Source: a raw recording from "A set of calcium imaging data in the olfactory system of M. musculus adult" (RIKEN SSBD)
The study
In vivo two-photon GCaMP imaging of the adult mouse olfactory system (sensory neurons, their axon terminals in glomeruli, mitral/tufted cells), comparing activity during nasal airflow and during odors at several dilutions.

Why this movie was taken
It is one trial of a concentration series that also includes guaiacol 1:8100 and 1:900, acetophenone and a blank. The mouse is living and tracheotomized, with artificial sniffing, one cycle per 0.6 s (inferred). GCaMP3 (brighter when calcium rises) is in mitral/tufted cells; that these are dendrites in glomeruli is inferred. Odor: guaiacol 1:2700, read from the file label. Stimulus times are not recorded; onset at about 55 s is inferred from other sampled trials in the series. Both panels show the same 505 x 24 µm strip, 0.66 µm per pixel, enlarged 3x. Top: fluorescence, fixed contrast, lightly smoothed. Bottom: dF/F against the mean of 48-53 s, 4 µm blur; black no change, red +30%, yellow +80%, white +150% or more, blue -25%, cyan -50%. 198 frames, 0.111 s apart, each the mean of 3 scans, cover 48.0-69.8 s of a 73 s recording. No motion or bleaching correction; detector offset not subtracted.

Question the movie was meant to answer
Does mitral/tufted calcium signal change around the inferred odor time, and if so where, when and in which direction, and does it follow the sniff cycle?

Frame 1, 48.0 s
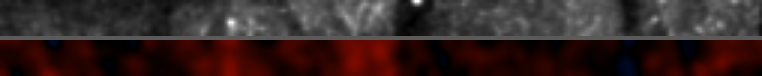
Mitral and tufted cells are the olfactory bulb's output neurons. Each typically sends one apical dendrite into a glomerulus, where its tuft receives glutamate from the axons of sensory neurons sharing one odorant receptor. Depolarization and spikes admit calcium, which brightens GCaMP3, while periglomerular and other interneurons can inhibit the same tufts. Air alone can drive this circuit: in rats, pulsed nasal airflow gives some mitral/tufted cells a respiration-like rhythm, probably because some sensory neurons are mechanosensitive (PMC3027679). Here artificial sniffing sets that drive at about one cycle per 0.6 s, and guaiacol will test which dendrites it excites or suppresses, and whether they stay locked to the sniff.

The strip crosses several patches of finely textured neuropil, probably glomerular tufts, separated by dark gaps that may be vessels or unlabelled tissue. Fine processes fan out in the patch beside the central gap, as expected of branching dendrites. The cells are in their pre-odor state and already fluorescent at rest. That fan-like patch and its starlike neighbour sit modestly above their own 48–53 s mean, by 7–9% on average and up to about 15% locally, while the others are within about 5%. The rise is small enough to be ongoing or airflow-driven activity; one frame cannot show sniff locking.

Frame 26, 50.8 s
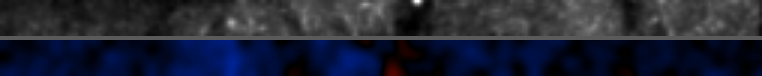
The output neurons' dendrites already follow the artificial sniff before any odor. Calcium in the starlike and fan-like patches rises and falls once every 0.6 s, by about 7% either side of the mean, cycle after cycle from 48.0 to 50.8 s and without a lasting trend. The dimmest patch and the broad patch across the central gap share the rhythm at about half that size. The likely cause is airflow itself: each pulse drives flow-sensitive receptor axons, which release glutamate onto the tufts. A no-odor trial of the same strip has the same rhythm.

The patches are not exactly in step. The fan-like patch peaks slightly ahead of the starlike one, so near 50.3 s it was raised largely alone. The patch beyond the narrow gap is only weakly rhythmic and drifts instead, above its mean near 48.5 s and a few percent below it at about 49.3–49.9 s.

The widespread dip at 50.8 s is an ordinary sniff trough, no deeper than the others. It is not inhibition, and the tissue does not move sideways enough to cause it.

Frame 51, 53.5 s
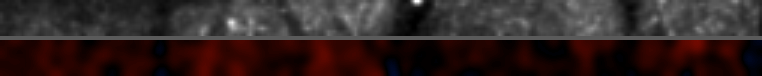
The output neurons' dendrites are still in their pre-odor state, and airflow keeps driving them at the sniff rate. Peaks of calcium follow the 50.8 s trough at about 51.1, 51.7, 52.2, 52.8 and 53.4 s in most patches, each 5–10% above the mean in the starlike and fan-like patches and smaller elsewhere, with no lasting gain or loss. A drive that repeats this regularly without building up fits one pulse of receptor-neuron glutamate per sniff, cleared before the next.

Brightness changing everywhere equally cannot explain it. At 52.2 s most patches rise while the dimmest tissue stays slightly below its mean, and at 53.1 s the fan-like patch dips more than the broad patch across the central gap. The fan peaks about 50 ms before its starlike neighbour on average, as expected if glomeruli receive the same airflow pulse at slightly different times. Processes keep their places to within about 0.3 µm, so sideways movement is not the source, though a small shift in depth remains possible.

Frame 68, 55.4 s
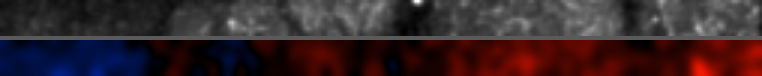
The output neurons' dendrites probably begin to respond to guaiacol. From 55.2 s a small focus beyond the narrow gap rises clear of its earlier fluctuations, to about 20% on average and 35% at its brightest by 55.3 s, and the broad patch across the central gap reaches about 10% by 55.4 s. Receptor neurons there probably add odor-driven glutamate to the airflow drive, but these are only a few frames, and a change in flow as odor is switched on could contribute.

Before this, the sniff rhythm continues everywhere. The dimmest patch peaks at 53.5, 54.1 and 54.8 s, only about 4% above its mean, with troughs about 5% below between them.

Then the dimmest patch misses its rebound due at about 55.3 s and stays some 5% low, while the starlike and fan-like patches rise on time at 55.2–55.3 s. Its drive from airflow may be failing as odor arrives, or inhibition may be holding it down; the loss is small. Opposite changes along the strip argue against a uniform brightness shift.

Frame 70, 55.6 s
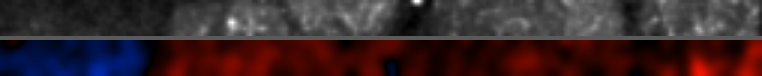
The output neurons' dendrites are now separating into regions that behave differently, which fits guaiacol beginning to act on top of the airflow drive. The small focus beyond the narrow gap stays above its pre-odor range throughout, easing to about 13% at 55.5 s and recovering to nearly 20% by 55.6 s, even as the starlike and fan-like patches pass through their sniff trough. The broad patch stays raised but weakens from 10% to 6%. That persistence makes a one-frame flicker unlikely and favours excitation, though 0.2 s is short.

By 55.6 s the starlike and fan-like patches rebound on the sniff rhythm to about 10% above their means, a swing of some 10–15 points in 0.1 s that is ordinary for this ripple. The farthest, dimmest patch stays about 7% low. It previously swung with its neighbour, so its missed rebound suggests a brief loss of airflow drive or weak suppression by interneurons.

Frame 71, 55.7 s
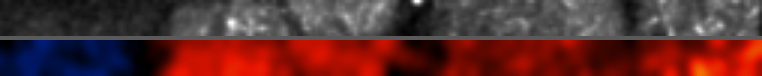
The output neurons' dendrites on both sides of the central gap gain calcium together, as expected if odor-driven glutamate is now recruiting more tufts. In 0.11 s the starlike patch climbs from 10% to 25% above baseline and the fan-like patch from 8% to 21%, both beyond any pre-odor sniff peak. The focus beyond the narrow gap reaches about 35% on average and 50% at its brightest, and the broad patch rises less, to around 14%.

The bright processes keep their places while the tissue between them brightens too, so sideways movement does not explain the rise. The upswing belongs to the sniff cycle: it follows the small 55.2 s peak by about one period, but is two to three times larger. Odor has therefore probably raised the size of the sniff-driven input rather than replaced its rhythm.

The dimmest patch stays about 5% low. Its weak dip is not deepening.

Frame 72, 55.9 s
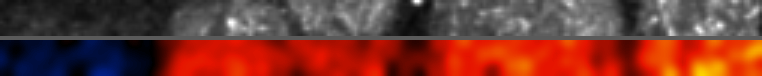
The output neurons' dendrites beyond the central gap now carry most of the calcium gain, which fits guaiacol driving some glomeruli more strongly or later in the sniff than others. Within about 0.1 s the broad patch climbs from 14% to just over 30% above baseline, and the tufts beyond the narrow gap double to about 40%, with their focus near 75% at its brightest. The thin process at their edge, silent until now, jumps to about 45%. The starlike and fan-like patches have nearly stopped rising, at 27% and 23%.

Because the gain is regional and the bright processes keep their places, neither a uniform brightness change nor sideways movement explains it. The broad patch was also raised at 55.4 s, dipped, and now rebounds about 0.5 s later, so its excitation is probably carried by sniff cycles. It is still climbing as the starlike and fan-like patches level off, so the same sniff seems to reach these glomeruli at different times.

The dimmest patch remains only about 4% low.

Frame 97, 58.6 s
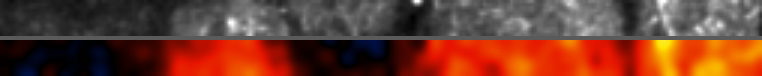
The output neurons' dendrites now show a sustained calcium gain that differs between glomeruli and rides on the sniff, the pattern expected if guaiacol excites receptor neurons feeding only some of them. Beyond the narrow gap, calcium builds sniff by sniff, with tuft peaks of about 43, 54, 66, 73 and 86% from 56.0 to 58.3 s, while the thin process, probably a dendrite, reaches about 115%. Each pulse lands before the last has decayed, so calcium or input strength accumulates. The broad patch is nearly at full size by 56.1 s and then swings between about 33% and 58%.

The starlike patch peaks at 40–45% every 0.6 s and falls to 10–20% between, roughly doubling its pre-odor ripple. The fan-like patch also gains, with peaks of 24% fading to about 16% and troughs near its mean. The peaks run in order within each sniff: starlike and fan first, tufts beyond the narrow gap about 0.1 s later, the broad patch about 0.2 s later. Odor input or local circuits therefore differ in delay between glomeruli. Structures hold their places to within about 0.3 µm, so movement is not the cause.

The dimmest patch returns to its mean with its sniff ripple less than half as large.

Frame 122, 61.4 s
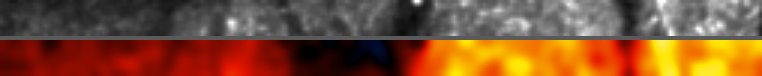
The output neurons' dendrites keep their glomerulus-specific excitation about six seconds after the inferred onset, still delivered in sniff-sized packets. The starlike patch repeats nearly identical cycles, about 45% at each peak and 20% between, every 0.6 s, so its input neither adapts nor grows. The tufts beyond the narrow gap hold peaks of 80–90% and the thin process peaks of about 95–115%. The broad patch sags a little, to peaks of 41–45%, which fits mild adaptation. The fan-like patch swings between its mean and about 15%.

The fixed order within each sniff continues: starlike and fan, then the tufts beyond the narrow gap, then the broad patch, so the broad patch is high as the starlike patch falls.

The last two or three tenths of a second break the pattern. The broad patch surges to 60% by 61.4 s, above any earlier peak, the starlike patch's latest peak is weaker, and the dimmest patch, which had crept up to about 5%, climbs to 16%. The stimulus or the circuit's balance is probably changing.

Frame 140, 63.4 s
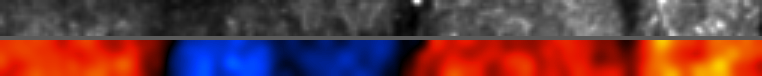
The output neurons' dendrites switch state in under a second, with neighbouring glomeruli going in opposite directions. Between 61.4 and 62.1 s the starlike patch falls from 20% above baseline to 15% below and then stays 15–20% low, nearly 30% at its bright centre. The fan-like patch also drops, averaging about 8% low. Over the same time the dimmest patch climbs from 16% to about 37% and holds, so its 61.4 s rise was the start of late excitation. The broad patch keeps about 50% until 62.1 s and then decays to just under 30%, and the thin process beyond the narrow gap falls to about 60%.

Guaiacol ending is the best explanation: trials at 1:8100 and 1:900 switch in the same patches, directions and moment, as a fixed valve time would require, and a no-odor trial does not. The dimmest patch would then show an off response, while the starlike patch loses drive or is held down by interneurons.

The starlike patch's sniff ripple shrinks to about a quarter of its size under odor while the fan's falls by only a third, so tissue movement shared by both is not what makes the ripple.

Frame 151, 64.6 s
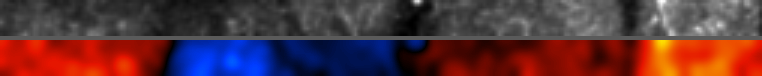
The output neurons' dendrites keep their sniff rhythm on top of slower states that differ between glomeruli. The fan-like patch rises from 12% below its mean to just under it at 63.6 s, falls by 63.9 s, rises slightly above it at 64.2 s and falls again by 64.6 s. Airflow pulses therefore still deliver glutamate there, and each cycle climbs a little higher, so its after-odor depression is lifting. Its processes keep their places and brighten with the tissue around them, as calcium would make them do.

The starlike patch ripples in nearly the same phase but stays 13–21% low, with a smaller ripple than before odor. Lasting suppression that also shrinks the sniff input favours lost excitatory drive, though inhibition could do the same. The dimmest patch swings between about 26% and 40%, peaking 0.1–0.2 s after the fan, so its late excitation is itself sniff-driven. The broad patch sinks from 27% to 13%. Beyond the narrow gap, tufts dip to about 30% at 63.8 s, recover to about 50%, and no longer follow each sniff reliably. If odor has ended, its after-effects decay very differently between glomeruli.

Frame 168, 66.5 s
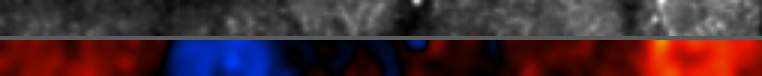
The output neurons' dendrites still follow the sniff while their slower excitation fades. Calcium peaks at 64.9, 65.5 and 66.1 s in the starlike, fan-like and dimmest patches and falls back between, as pulsed glutamate from airflow-driven receptor neurons would make it do. The fan-like patch now crosses its mean at each peak, by about 3–5%, so it is nearly back to its pre-odor range.

Beneath the ripple, tufts beyond the narrow gap decline from about 50% at 64.9 s to just over 30%, and the thin process from about 70% to 45%, without a reliable sniff rhythm. This excitation outlasts its own sniff coupling, so it is probably slow decay of calcium or of glutamatergic drive rather than fresh odor pulses. The broad patch slips to 6–13%. The dimmest patch loses height with each cycle, peaks falling from 36 to 28% and troughs from 26 to 12%, so its low at 66.5 s is a sniff trough on a real decline.

The starlike patch stays 11–20% low even at its peaks. Its suppression has not lifted as excitation elsewhere declines, favouring lost drive or lingering inhibition over a passing swing.

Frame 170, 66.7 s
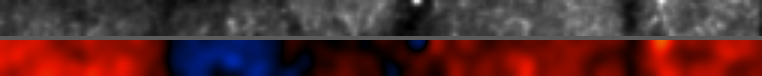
The output neurons' dendrites take another sniff-timed step in calcium. The dimmest patch climbs from 12% to 23% above baseline within 0.2 s, the fan-like patch edges 3–6% above its mean, and the broad patch rises from 6% to 14%. This upswing falls about 0.6 s after the 66.1 s peak, as expected if each airflow cycle still delivers glutamate.

Beyond the narrow gap, calcium goes the other way: the tufts' interior halves from about 25% to 12%, and the thin process at their edge drops from 46% to 34%. These dendrites have not kept a steady sniff rhythm since their strong excitation began to fade, so this is probably loss of the remaining odor-linked excitation in an irregular step rather than a reversed sniff phase. Opposite changes rule out a uniform brightness shift.

The starlike patch lifts from 16% to 9% low, so the airflow pulse reaches it but does not cancel its suppression.

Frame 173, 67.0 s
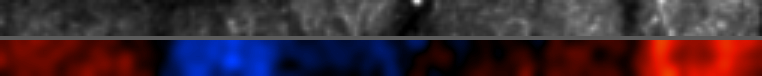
The output neurons' dendrites enter the falling half of the sniff cycle as glutamate release pauses between airflow pulses. From 66.7 to 67.0 s the dimmest patch drops from 23% to 10% above baseline, the broad patch sinks from 14% to 4%, and the fan-like patch slips from just above its mean to 5–8% low. Calcium is removed fast enough for GCaMP3 to show it: the indicator's decay in beating heart cells is about 0.2 s (PMC4630588), and the fan's fall here takes about as long.

Beyond the narrow gap, calcium stops falling and edges up from about 20% to 25%, more at the rim than inside. One such reversal does not establish a different sniff phase there; the residual excitation is simply uneven.

The starlike patch deepens from 9% to 16% low, slightly over 20% at its bright centre, so the sniff ripple continues on top of its suppression. Its processes and the fan's keep their places.

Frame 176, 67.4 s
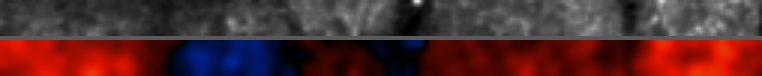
The output neurons' dendrites take another sniff-timed rise, and this time every patch joins it, though they peak in sequence. The fan-like patch jumps from 5% low to 4% above its mean by 67.1 s, peaks near 8% at 67.3 s, then starts to fall. The tufts beyond the narrow gap fill in to just over 30% and ease by 67.4 s. The dimmest patch is still climbing then, from 10% to 22%, as is the broad patch, from 4% to 11%. The upswing comes about 0.6 s after the last, as expected if each airflow cycle still delivers glutamate. The late peaks of the dimmest and broad patches repeat an order already seen in earlier cycles, so their input probably arrives later or their calcium clears more slowly.

The starlike patch is lifted from 16% to about 7–8% low, so its suppression is lessened but not cancelled. The fan's processes stay in place as the whole patch brightens, which fits calcium rather than movement.

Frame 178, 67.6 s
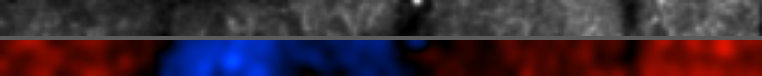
The output neurons' dendrites fall together into the next sniff trough, about 0.6 s after the fall that began at 66.7 s, as expected when glutamate release pauses between airflow pulses. The fan-like patch drops first and fastest, from 4% above its mean to 5% low within 0.1 s and 7% low by 67.6 s. The dimmest patch declines more steadily, from 22% to 11% above baseline, and the broad patch slips from 11% to 7%. The tufts beyond the narrow gap join this fall, from 26% to about 17%, although they do not follow every sniff, so part of their loss is probably the continuing fade of odor-linked excitation.

The starlike patch sinks from 8% to about 17% low, and nearly 25% at its bright centre. Its suppression thus returns in full once the sniff's lift passes, probably through reduced drive or lingering inhibition. Its internal structure is unchanged apart from being dimmer, so a focus shift is an unlikely cause.

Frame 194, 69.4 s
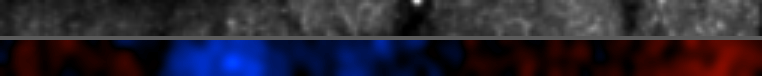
The output neurons' dendrites are losing the last of their slow excitation, while the sniff-timed ripple carries on beneath it. The dimmest patch reaches about 20% above baseline near 68.0 and 68.5 s but only half that at 69.1 s, and is at 2% by 69.4 s. Both its peaks and its troughs have therefore dropped, so this is fading late excitation rather than one sniff trough. The broad patch is close to baseline, and the tufts beyond the narrow gap ease from about 17% to 9%, as expected some seconds after odor drive ends.

The fan-like patch swings between about 7% low and 8% high, peaking at 67.8, 68.5 and 69.0 s; its mean and its ripple are back to what they were before odor. The starlike patch follows it, swinging between about 6% and 18% low, so its suppression has lasted nearly 8 s and outlives most of the excitation. Its mean is nonetheless slowly rising and its ripple growing, as drive from airflow returns. The tufts beyond the narrow gap rise a little at 68.6–68.8 s as the others dip, an irregular fluctuation rather than a stable phase.

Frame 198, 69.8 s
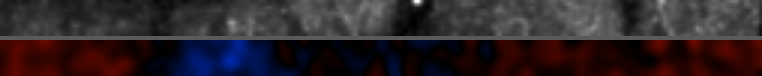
The output neurons' dendrites pass through one more sniff cycle, with most of the odor-linked calcium gone. The fan-like patch climbs from 7% low to 9% above its mean by 69.6 s and is back at its mean by 69.8 s. This peak comes 0.6 s after the one at 69.0 s, so airflow-driven glutamate probably still arrives with each cycle. The dimmest patch again lags, rising from 2% to 7% by 69.8 s, slightly short of its previous peak; little of its late excitation remains.

The starlike patch lifts from 16% to about 5% low, touching its mean at one edge, then starts to sink again. It was 12–13% low at its peaks six to seven seconds ago, so its suppression is relaxing slowly.

Overall, calcium changed from about 55.2 s in both directions, by glomerulus, with a sniff-timed ripple from the first frame to the last. Stimulus times are unrecorded, but guaiacol trials at two other dilutions repeat the slow changes and a no-odor trial lacks them, so odor is the likely cause.

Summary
Mitral and tufted cell dendrites collect glutamate from sensory axons in glomeruli, while interneurons can restrain them; GCaMP3 reports the resulting calcium. From 48 to 55 s, under airflow alone, calcium already rose and fell once per 0.6 s sniff, by about 7% either side of the mean in the starlike and fan-like patches. From 55.2–55.9 s it climbed. Beyond the narrow gap it built over successive sniffs to about 85%, and 115% in a thin dendrite-like process. The broad patch reached about 58%, the starlike patch cycled between 20% and 45%, and the fan-like patch gained only about 8%, as expected if guaiacol drives only some glomeruli strongly.

At 61.4–62.1 s the pattern reversed. The starlike patch fell to 15–20% below baseline and the fan-like patch to about 8% below, the dimmest patch rose to about 37–40%, and excitation across the central gap began to decay after a last surge. Odor ending is the best explanation. Excitation faded until 69.8 s; the fan-like patch recovered, and the starlike patch was still about 10% low on average.

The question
Yes. Calcium changes after the inferred onset, in both directions and by region. Increases start at 55.2–55.9 s and last until about 61.4 s. The 63.4 s frame best shows the opposite states: starlike patch low, dimmest patch and tufts beyond the narrow gap high. The decreases and the dimmest-patch increase come at 61.4–62.1 s.

It follows the sniff. The 0.6 s ripple is present before odor, nearly doubles in the starlike patch and grows about threefold or more across the central gap during odor, and shrinks in the starlike patch when suppressed. No airflow trace was recorded, so locking rests on the matching period. Movement is at most a minor contributor: sideways shifts stay below 0.3 µm, and in an acetophenone trial the starlike ripple nearly vanishes while the adjacent fan's doubles.

Guaiacol is well supported as the cause. Trials at 1:8100 and 1:900 repeat the same slow changes in the same patches at nearly the same times, the no-odor trial shows only drifts of about 6% or less, and acetophenone gives a different map. One trial per dilution and unrecorded valve times remain the limits.

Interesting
1. The starlike patch switches from excitation to about 8 s of suppression, as it does at both other guaiacol dilutions. After acetophenone the fan-like patch, which that odor excites most, does the same. The broad patch and tufts beyond the narrow gap do not, so excitation alone is not enough. I am confident of the decrease, less of its cause. Elsewhere, suppressed mitral/tufted calcium usually came with reduced glutamate (PMC8059884), which favours lost drive over lateral inhibition. Imaging glutamate and calcium together here would test this.

2. The dimmest patch rises mainly as its neighbour falls. It is probably an odor-off response or release from inhibition; some juxtaglomerular neurons are known to fire at odor offset, with a delay that grows with odor duration (PMC3578271). At 1:900 its rise starts about a second or two earlier, so slow recruitment may add to it. The link between the two patches is a guess. Varying odor duration with recorded valve times, then silencing interneurons, would test both ideas.

3. During odor the patches peak in a fixed order within each sniff: starlike and fan first, tufts beyond the narrow gap about 0.1 s later, the broad patch nearly 0.2 s later. Before odor these lags are only about 50 ms or less, and both other guaiacol dilutions give the same order, so the timing seems set by the odor. Confidence is fairly high for the order, low for whether input timing or calcium kinetics sets it. Faster imaging of sensory terminals and dendrites, aligned to recorded airflow, would separate these.

